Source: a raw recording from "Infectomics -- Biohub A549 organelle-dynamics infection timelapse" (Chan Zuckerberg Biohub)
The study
An archive of live A549 human lung adenocarcinoma cells carrying fluorescent reporters, filmed in 3D on the Mantis label-free and light-sheet microscope, uninfected or infected with a flavivirus. With this marker there are 45 Zika fields (MOI 5, five wells) and 9 uninfected fields (one well).

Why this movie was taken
It is one field of that collection, made to follow organelles during infection; it was not chosen for what it shows. Cells received Zika virus at MOI 5. Left: fluorescence, green = SEC61B (endoplasmic reticulum), magenta = pAL17 (viral infection reporter). From general knowledge, not the record, such sensors are ER-anchored and move to the nucleus when cut by the viral protease. Right: label-free phase of the same field, one plane. 57 frames, 30 min apart, from 5 to 33 h after infection (taking the archive's hours post perturbation as the first frame); 0.260 µm per pixel at full file size. Nine frames are empty and shown black. Fluorescence is a projection that may not span the whole cell depth, shown at gamma 0.7 with fixed contrast; bright parts can saturate. Bleaching, drift and focus are uncorrected. Fields of one well may overlap.

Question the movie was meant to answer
Do the ER, the reporter's distribution and cell shape change over this period, and if so when and in which cells?

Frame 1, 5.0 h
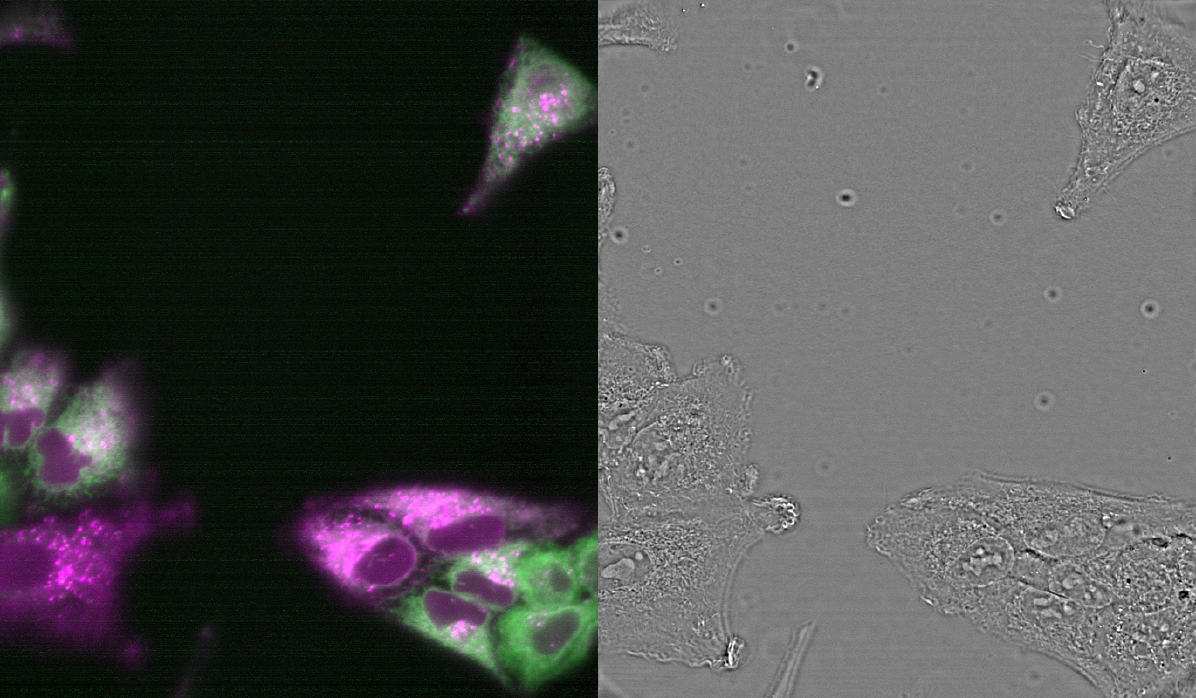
These A549 lung carcinoma cells carry SEC61B, a subunit of the ER's protein-conducting channel, as an ER marker, together with the pAL17 infection reporter. The ER normally runs from the nuclear envelope into peripheral sheets and tubules, where secretory and membrane proteins are made. Zika is known to take over this membrane: its polyprotein is translated and inserted there, the NS2B-NS3 protease cuts it on the cytosolic side, and replication sites form as pockets in the ER, often gathering beside the nucleus. If pAL17 works as such sensors usually do, protease activity should release it into the nucleus.

At 5 h the cells still look healthy. They are spread and adherent, in small groups beside open substrate, with clear nuclei and nucleoli in phase. SEC61B outlines nuclei and grades into a lacy periphery, without an obvious compact mass. pAL17 is mostly perinuclear and in bright puncta, perhaps Golgi, lysosomes or aggregates. Nuclei already contain a dim, even pAL17 signal, but it is weaker than the brightest cytoplasm, so this is a baseline and not clear evidence of cleavage. Expression varies: one cell at the lower left has pAL17 but almost no SEC61B, while some neighbours in the right-hand group show mainly SEC61B. Each cell must therefore be compared with itself over time.

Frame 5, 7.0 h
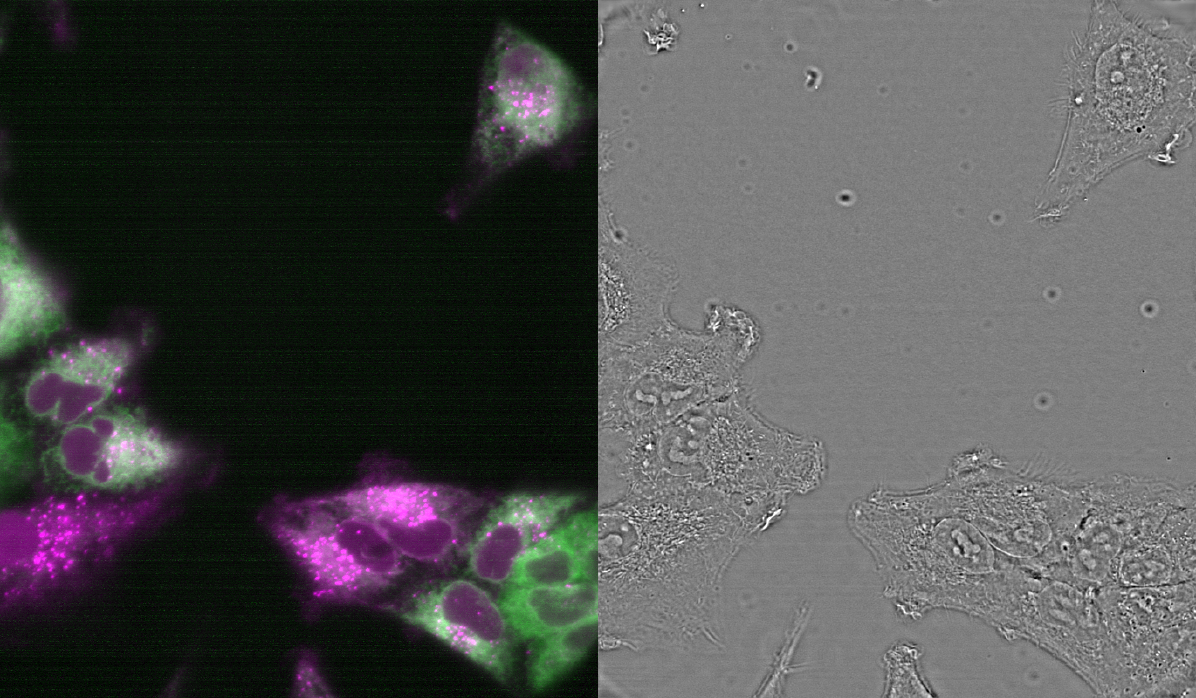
The cells spend these two hours mainly migrating, and only the reporter-only cell hints at protease release. Lamellipodia and ruffles form and retract at free edges within a frame or two in phase, so actin-driven motility and adhesion remain intact, and the isolated cell keeps reshaping its tail.

The clearest organelle change is in the lower cell of the left-hand pair. Its already indented nucleus now shows small rounded lobes, or possibly micronuclei, with SEC61B-lined borders, beside dense ER that compacts by 6.5 h and then extends toward the advancing edge. Zika replication compartments are known to indent nuclei in this way, but the indentation was present at 5 h, and a centrosome-Golgi region or migration-related polarity could do the same.

In the reporter-rich cells of the right-hand group, pAL17 changes from a fairly even perinuclear haze to distinct puncta beside the nuclei, perhaps endolysosomal trafficking or aggregation, though focus may contribute. Nuclear pAL17 stays near baseline in the SEC61B-positive cells. In the reporter-only cell it climbs from 6.5 h to about a third above its 5 h level, perhaps the first cleavage, although a change in nuclear height could contribute.

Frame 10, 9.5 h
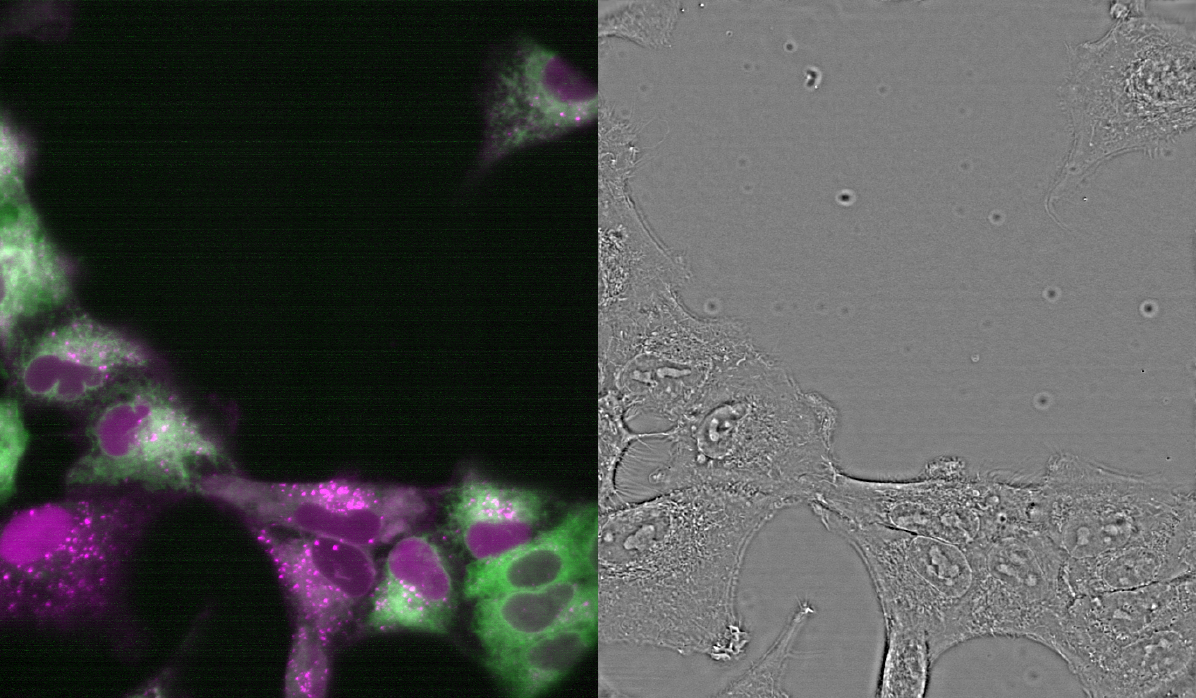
The first cells now show the redistribution expected if viral protease is cutting pAL17. In the reporter-only cell at the lower left, the nucleus is clearly brighter by 8 h and outshines most of its cytoplasm by 9.5 h, while its bright puncta become sparser. Smaller nuclear gains appear in the SEC61B-positive cell beside the two reporter-rich cells, in the lower cell of the left-hand pair, and in the isolated cell. The reporter-rich pair keeps darker nuclei even as its puncta disperse, so loss of puncta alone does not report cleavage. This cell-to-cell difference argues against a field-wide focus change and probably reflects staggered viral translation, though nuclear thickness and position could explain the weaker gains.

SEC61B remains reticular and cells stay spread, so any protease activity precedes obvious ER collapse or rounding here. The left and right groups make contact between 8.5 and 9.5 h, as a reporter-rich cell stretches a process to its neighbours, showing that motility and adhesion persist.

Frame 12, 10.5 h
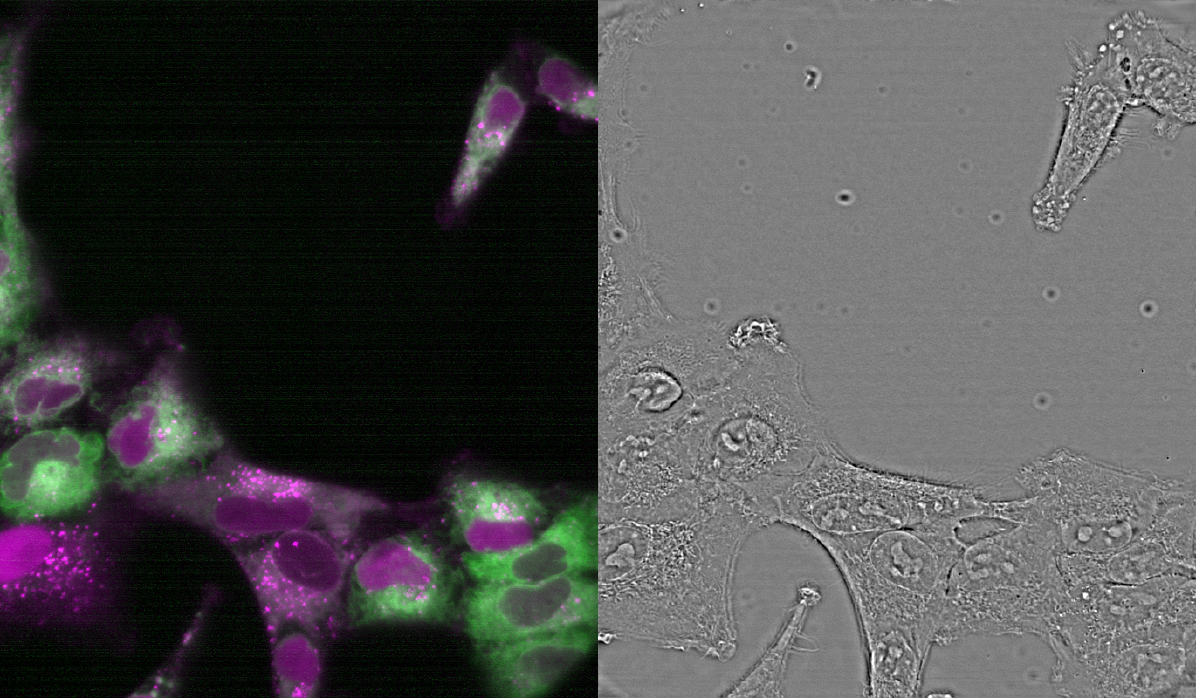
The isolated cell divides. It was spread, with a clear nucleus, at 9.5 h. By 10 h it has pulled in to a compact body tethered by retraction fibres, and phase shows two facing sets of chromosomes, matched by two voids in pAL17, as expected in late anaphase. At 10.5 h two daughters lie joined by a narrow bridge, each with ruffling or blebbing edges and a re-formed nucleus at least as bright in pAL17 as before division. Exposure to Zika has therefore not blocked the cell cycle here. Reporter released before mitosis can re-enter new nuclei, so nuclear pAL17 in the daughters need not mean new cleavage.

A SEC61B-rich cell moving into the left-hand group now has a nucleus curved around a compact ER mass. This could be a replication site or a centrosome-Golgi region; its pAL17 is too weak to decide.

The reporter-only cell keeps its bright nucleus, so release persists, while the reporter-rich pair still shows none. A third cell below that pair brings a fairly bright nucleus into view.

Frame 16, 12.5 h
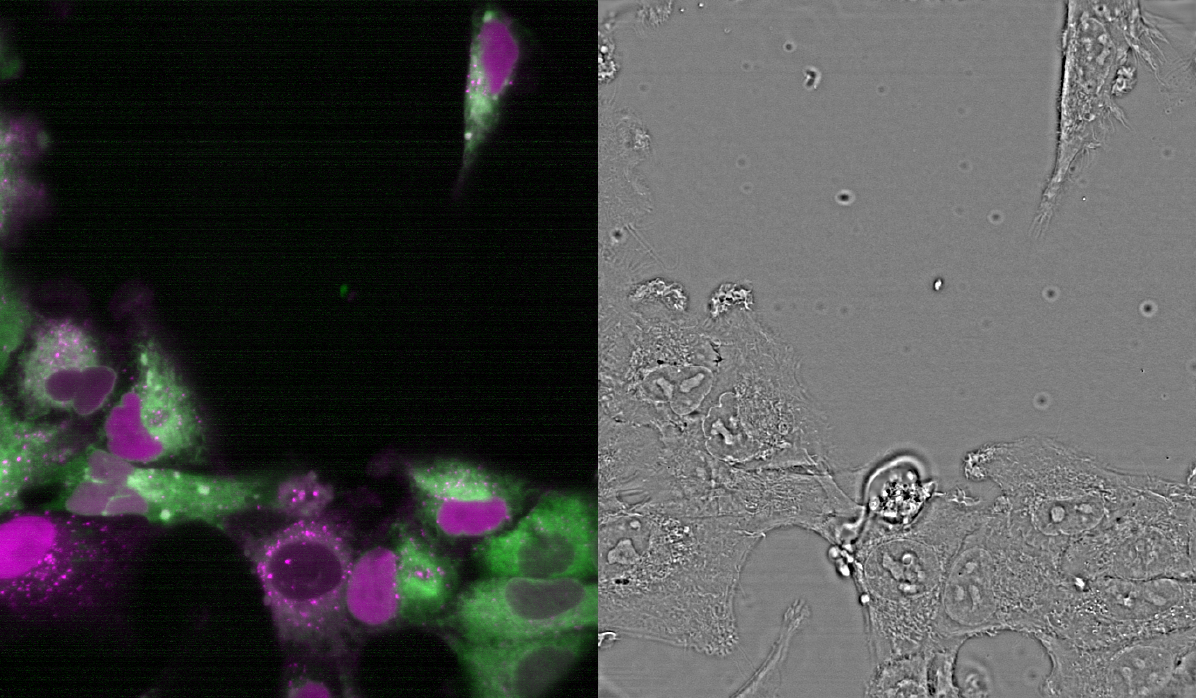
Two processes now separate: protease release spreads to more cells, and one cell dies without having shown it. The upper cell of the reporter-rich pair is still spread at 11 h, its nucleus no brighter than its cytoplasm. By 11.5 h a rounded, blebbing body occupies its place, and by 12.5 h this is a granular remnant inside a swollen membrane with a few pAL17 puncta. This is probably apoptosis becoming secondary necrosis; infection may be the cause, but the reporter does not show it. Its partner stays attached with a dark nucleus.

Nuclear pAL17 strengthens in the lower cell of the left-hand pair, in the SEC61B-positive cells beside the dead cell, and in the isolated cell's daughters. The lower daughter keeps brightening two hours after division, which supports cleavage over inheritance alone; its sister has left the field by 12.5 h.

The SEC61B-rich cell extends into the vacated space. Its nucleus becomes multilobed around the compact ER, nuclear pAL17 rises slightly, and bright SEC61B globules appear from 11.5 h, then in its neighbour by 12 h. ER reorganisation thus accompanies nuclear reporter gain here, probably replication-related, though squeezing during migration could also deform the nucleus.

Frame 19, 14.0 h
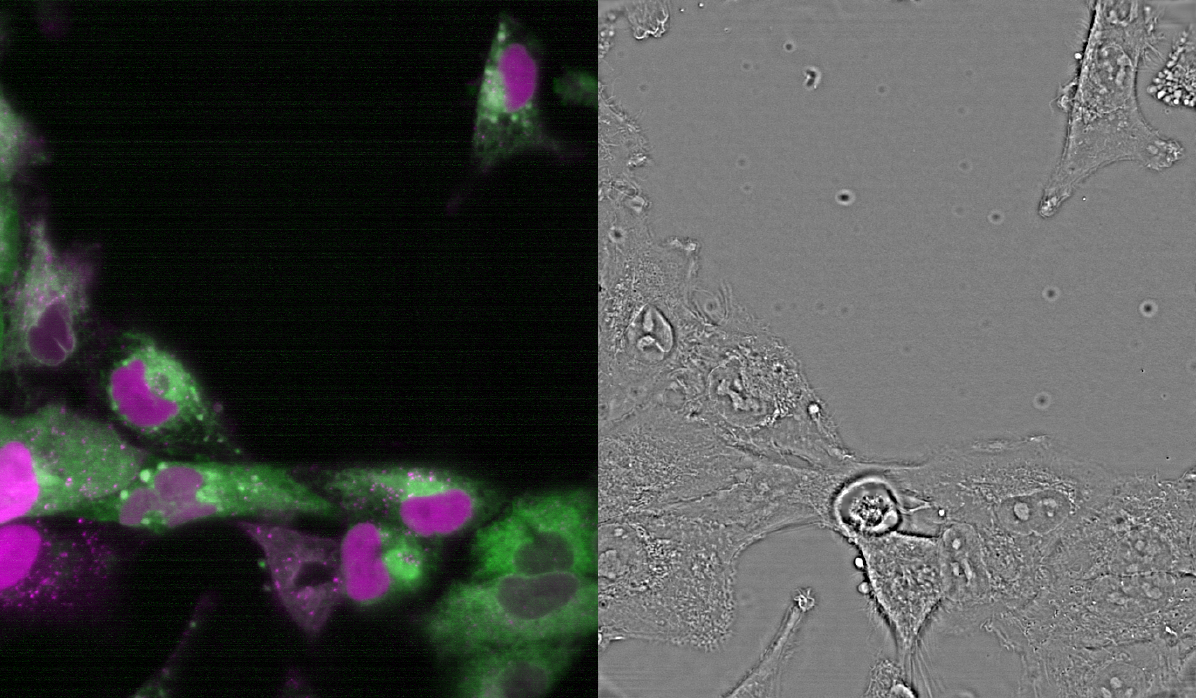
Protease release now goes with a recurring ER form, while a second reporter-rich cell rounds toward division without release. In the lower cell of the left-hand pair and the SEC61B-positive cell near the remnant, bright nuclei bend around dense ER with a SEC61B-poor centre containing pAL17 puncta. In astrocytoma cells Zika gathers ER into a ring around the centrosome and Golgi and dents the nucleus into a bean shape (PMC8699624), so a replication region and a centrosome-Golgi area may be the same place here; these markers cannot confirm either.

The SEC61B-rich cell bridges to the right-hand group by 13.5 h. Its SEC61B globules become larger and gather behind the still multilobed nucleus, and similar globules appear in the isolated cell's lower daughter, suggesting ER whorls, swollen cisternae or overexpressed protein.

The dead cell's partner keeps a round, dark nucleus through 13.5 h. By 14 h it has retracted into a triangle on fibres, its nuclear outline and nucleoli are gone in phase, and a dark bar excludes pAL17. This is probably mitosis, with condensed chromosomes excluding a reporter now spread through the cell. The upper left-hand cell's nucleus folds deeply without brightening, so nuclear deformation alone does not report protease activity. The very bright nucleus at the left edge has moved into view.

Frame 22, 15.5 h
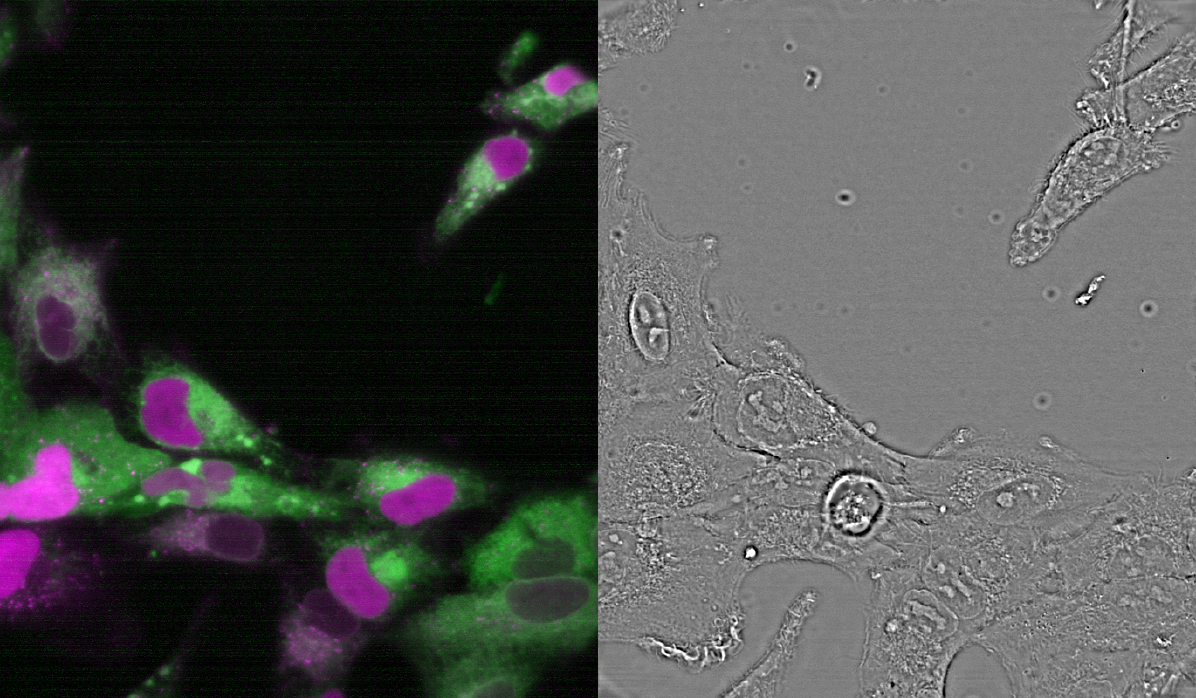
The dead cell's partner completes mitosis without protease release. By 14.5 h two smaller cells lie apart, each with a dark nucleus rimmed by pAL17, one of them two-lobed, and perinuclear puncta, and both respread by 15.5 h. In the daughter nearer the SEC61B-rich cell the nucleus holds only about 40% of the perinuclear reporter level, so passing through mitosis does not by itself load pAL17 into nuclei. This strengthens cleavage as the source of the bright nuclei in the isolated cell's daughters, and shows no clear protease release in this lineage.

In the cells with release, ER reorganisation continues. The very bright nucleus at the left edge goes from oval to deeply notched beside dense SEC61B, while the lower cell of the left-hand pair keeps its ER mass, whose SEC61B-poor centre becomes less distinct. In the SEC61B-rich cell, globules appear to merge into larger bodies wedged between nuclear lobes, perhaps swollen or stacked ER. The upper left-hand cell and right-hand pair retain dim nuclei, so responses remain staggered.

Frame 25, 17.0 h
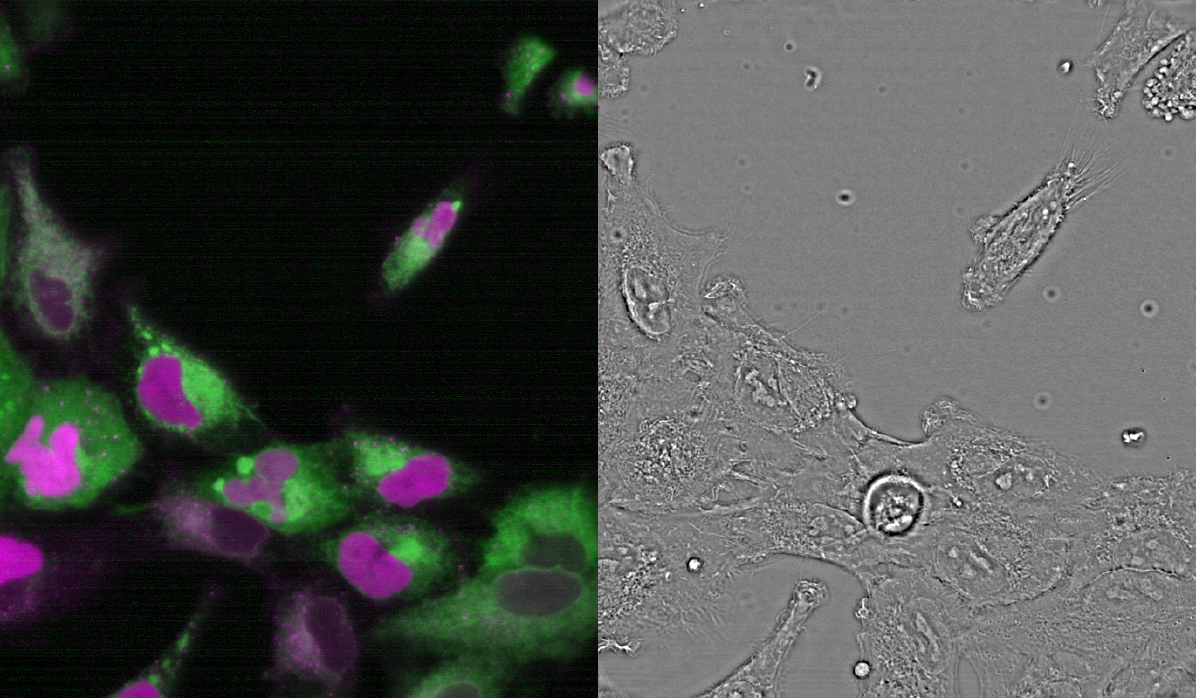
Infection effects are now diverging: protease-positive cells keep remodelling, and some contract and bleb. At the field edge beside the isolated cell's lower daughter, a cell with a pAL17-filled nucleus is covered in blebs by 16.5 h. It may be the upper daughter returning after leaving the field at 12.5 h, or a different cell with a brighter nucleus. A blebbing cell at the same edge at 13.5–14.5 h gave way to a spread one by 15 h, so this may be reversible contraction rather than apoptosis. The lower daughter pulls away, leaving retraction fibres, and narrows. Its nucleus becomes constricted and uneven in pAL17 by 17 h, perhaps from cell narrowing or early injury.

The SEC61B-rich cell retracts its long tail and shortens, yet its nucleus stays multilobed around rounded SEC61B bodies, so elongation during migration alone is a poorer explanation. The very bright left nucleus also becomes finger-lobed. In the lower cell of the left-hand pair, SEC61B globules fade from one end and appear along a new process at the other, while the ER mass stays by the nucleus, suggesting that the two are separate ER structures.

The mitotic daughters, upper left-hand cell and right-hand pair still show no clear release.

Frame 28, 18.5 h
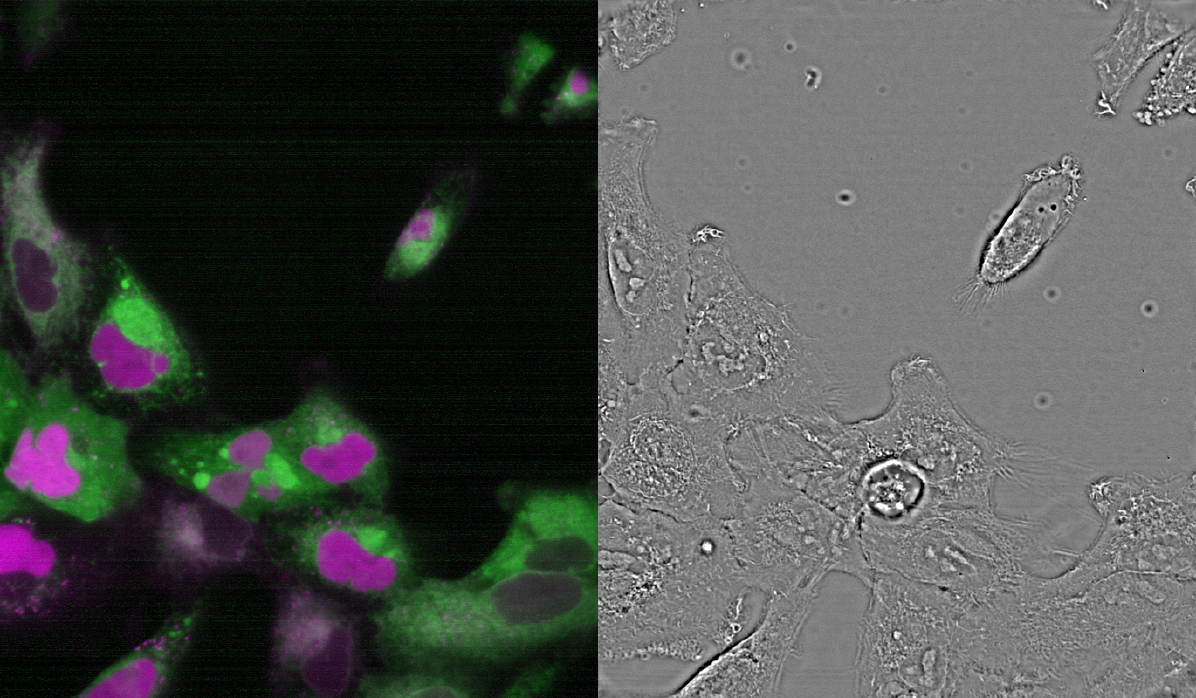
The isolated cell's lower daughter survives a bout of cortical blebbing. It contracts to a small oval by 17.5 h, stays rimmed with blebs at 18 h, then re-elongates with a smooth edge and ruffles at its upper end by 18.5 h. Such reversal points to transient actomyosin contraction with weakened adhesion, although its nuclear pAL17 stays uneven and probably dims. The cell at the field edge cycles too: it extends a ruffled front with few blebs at 17.5 h, then is rimmed with blebs again at 18 and 18.5 h, keeping its pAL17-filled nucleus.

Among protease-positive cells, nuclear deformation advances beside the ER. In the lower cell of the left-hand pair the ER mass rounds up, while a small pAL17-filled lobe appears at the nuclear edge by 18 h and is distinct, with a SEC61B border, by 18.5 h: a nuclear bud or micronucleus. Both SEC61B-positive cells near the remnant, and the reporter-only cell, acquire more indented nuclei. Pushing by reorganised ER or a weakened lamina could explain this.

The SEC61B-rich cell re-extends, scattering small globules into its process. The mitotic daughters and right-hand pair remain without clear release.

